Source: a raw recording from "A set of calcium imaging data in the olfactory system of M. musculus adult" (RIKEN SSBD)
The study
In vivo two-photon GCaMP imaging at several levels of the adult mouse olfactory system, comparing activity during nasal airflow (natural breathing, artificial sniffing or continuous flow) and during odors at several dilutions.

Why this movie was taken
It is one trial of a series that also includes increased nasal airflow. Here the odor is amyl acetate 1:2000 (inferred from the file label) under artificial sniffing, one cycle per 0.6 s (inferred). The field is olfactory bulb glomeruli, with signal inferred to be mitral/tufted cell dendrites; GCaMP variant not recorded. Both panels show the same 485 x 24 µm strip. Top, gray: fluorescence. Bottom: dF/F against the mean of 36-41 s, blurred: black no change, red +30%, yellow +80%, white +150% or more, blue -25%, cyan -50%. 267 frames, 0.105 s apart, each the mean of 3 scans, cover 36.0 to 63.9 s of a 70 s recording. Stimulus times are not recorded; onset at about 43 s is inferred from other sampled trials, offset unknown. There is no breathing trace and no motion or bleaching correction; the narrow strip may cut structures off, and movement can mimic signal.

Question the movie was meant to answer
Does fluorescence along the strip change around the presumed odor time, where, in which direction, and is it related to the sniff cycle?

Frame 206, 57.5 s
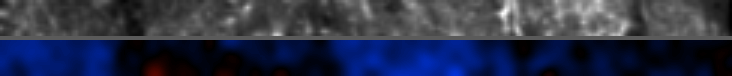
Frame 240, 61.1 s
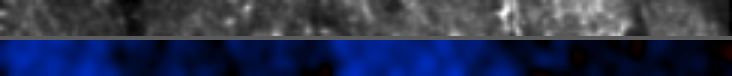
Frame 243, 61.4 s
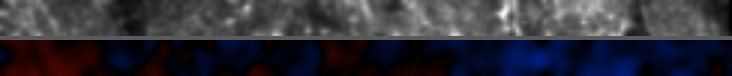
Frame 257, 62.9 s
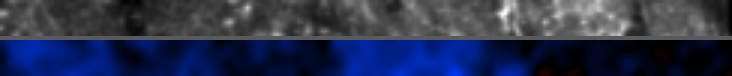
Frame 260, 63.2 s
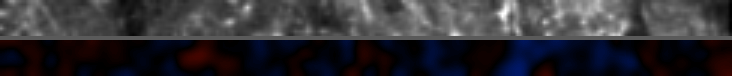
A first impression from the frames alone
A post-odor undershoot is confined to the regions that had responded, including one whose response ended long before. Seen: around 55.8 s all responding regions drop within about a second to below baseline, while the opposite end and 100 µm stretch show no such step. The middle, whose sniff average had returned to baseline by about 47 s, also drops by about 5% and stays 5-9% low to the end of the movie. Inference: a hidden balance of sustained odor drive and inhibition in the middle during the odor would explain why odor removal lowers it: excitation stops and slower inhibition remains. Adapted sensory input is an alternative. Later decline also in the opposite end means slow drift may contribute to the duration.

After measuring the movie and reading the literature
Glomeruli dim below baseline when a stimulus ends
When a nasal airflow increase apparently ended, every stretch of the imaged mouse olfactory bulb that had lit up fell below its starting brightness; after an odor the same kind of drop was present but small, only partly confined to responding regions, and mixed with slow drift.

What the claim most needs, a stimulus-free trial, a repeat and known valve times, could not be had, and one test came out partly against it: in the odor movie the low level is not confined to the responding regions.

After the presumed end of odor, responding parts of the strip of inferred mitral/tufted dendrites do fall quickly, with half-times near 56 s. In 8 µm bins, 33 of 37 responders step down by more than their own plateau fluctuation, by 9.4 points on average, against 9 of 17 non-responders, by 2.3 points. But the early undershoot differs only modestly (-5.5 against -3.3%), and by 61-63.6 s it does not differ (-5.9 against -6.0%). Its depth does not follow the size of the odor response (r = -0.16). Slow drift therefore explains much of the level and probably most of its duration.

The middle, on which the first reader built the hidden-balance idea, is the weakest part. Its step of 6.9 points is matched by 6.6 points at 50.5 s in the same trace, with no known stimulus change; 7 of 11 of its bins pass their null; and it already stood at -5.3% before the odor. A neighbouring stretch, 355-412 µm, is a better odor example: near baseline before offset, then -9.6%, then recovering.

The airflow trial is clearer. All 43 of 43 responding bins drop beyond their null and lie below -5%, averaging -19.4%, against -2.8% in non-responders. The middle had returned to baseline and then fell to -30%. The 23 bins whose response had faded all drop. Depth follows how much the response had decayed (r = -0.79). A region excited by odor, 355-412 µm, moves only -1.0 here, so a shared movement or lamp change is unlikely. Against this reading, 338-352 µm sinks to -10.7% without any response to airflow.

The drop is seen; its cause is untested. A drive that adapts during the stimulus predicts it, and I rank that first at 55%. Inhibition outlasting excitation predicts the same curve. Averaging and the cropped excerpt could not create the drop, though the choice of baseline changes its depth.

The probable source, Iwata et al. 2017, is known here only from a reference list. The nearest opened paper, PMC6662826, already counts suppressed mitral/tufted responses after odor and changes them by removing inhibition; reduced glutamate usually accompanies suppression (PMC8059884). What is left as new is a below-baseline drop after an airflow increase in one strip and one trial, with no claim beyond it.

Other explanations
1. Inhibition outlasting excitation, including the first reader's hidden balance in the middle: about 20%. For: airflow trial, middle at -1 to -3% before offset, then -30%. Against: no direct evidence; the odor-trial middle step is not above that region's own fluctuation; 25 and 23 bins behave this way, so nothing is special about the middle. Missing test: inhibition block, sensory-terminal imaging.

2. Slow drift, bleaching, axial movement or blood volume: about 20% for the odor-trial undershoot, and likely the main cause of its duration; below 5% for the airflow undershoot. For: late level -5.9% in responders and -6.0% in non-responders; middle and end region correlate in quiet periods (r = 0.55); middle sniff modulation falls about in proportion to F (11.2 to 10.4%); the strip at 413-421 µm beside the last gap is at -7.9% after odor offset and at -8.0% after airflow offset without an airflow response. Against: half-fall timing at about 56 s, recovery in two regions, dependence on stimulus.

3. Airflow change from odor delivery: about 5%. Against: the airflow-responsive end (onset +73) shows +0.5 at odor onset.

4. Baseline definition. GCaMP decay alone cannot go below baseline, but the middle had already sagged by 41-43.4 s, so the 36-41 s baseline overstates its odor undershoot (-9.9 against -4.6 points).

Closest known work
Nearest opened: PMC6662826. Mitral/tufted 'Off' period after odor, by spikes and calcium; excited and suppressed responses counted; altered when EPL interneuron GABA release is removed. Same: post-odor suppression of output cells is a known category, affected by inhibition. Different: cells, not glomerular dendrites; no airflow stimulus. Left as new: only that an airflow increase is followed by a below-baseline drop in 43 of 43 responding bins of one strip, in one trial.

Other opened papers:
- PMC8059884: suppressive mitral/tufted calcium nearly always accompanies reduced glutamate; sensory adaptation offered as a cause. Mainly during odor, 2-4 s stimuli.
- PMC4585128: 30 s odor lowers later glomerular responses for minutes; title attributes it to reduced peripheral input. Tests later responses, not baseline after offset.
- PMC6397952: cells coding concentration decrements; history-dependent adaptation proposed.
- PMC3578271: OFF and inhibited juxtaglomerular neurons.
- PMC8578712: suppressed mitral/tufted calcium persists after GABA-B block.
- PMC12506969: airflow discrimination; no offset undershoot in the passages read.
- PMC3610170: offset-related changes partly follow sniffing.
- PMC8127944, PMC4219419, PMC11908152, PMC3027679, PMC6175855 (searched inside): no post-stimulus undershoot in matching passages.
Not opened: PMC6596515 (airflow patterns in the bulb) is not in the open collection.

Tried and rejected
- In-plane movement as cause: shifts at most 0.2 µm. Axial movement not testable.
- Splices, repeated frames, saturation: none of note.
- Projection, averaging and excerpting: averaging 3 scans and my one-cycle average blur timing by up to about 0.6 s but cannot create a drop below baseline; partial-cycle aliasing is avoided by whole-cycle windows. The fixed 36-41 s baseline can shift levels (it did for the middle) but not steps. Detector offset changes percentages, not signs. The excerpt ends at 63.9 s, so recovery is mostly unseen.
- Brightness-quartile test for optical loss: not decisive.
- Nuisance regression with silent regions: keeps a middle step of about 5 points but nearly none of the undershoot against the pre-odor level; invalid for 338-352 and 424-470 µm, whose fit window includes their sustained response.
- Earlier idea that the odor undershoot scales with the onset response: rejected by r = -0.16 and 0.16.
- First regression script failed on syntax.

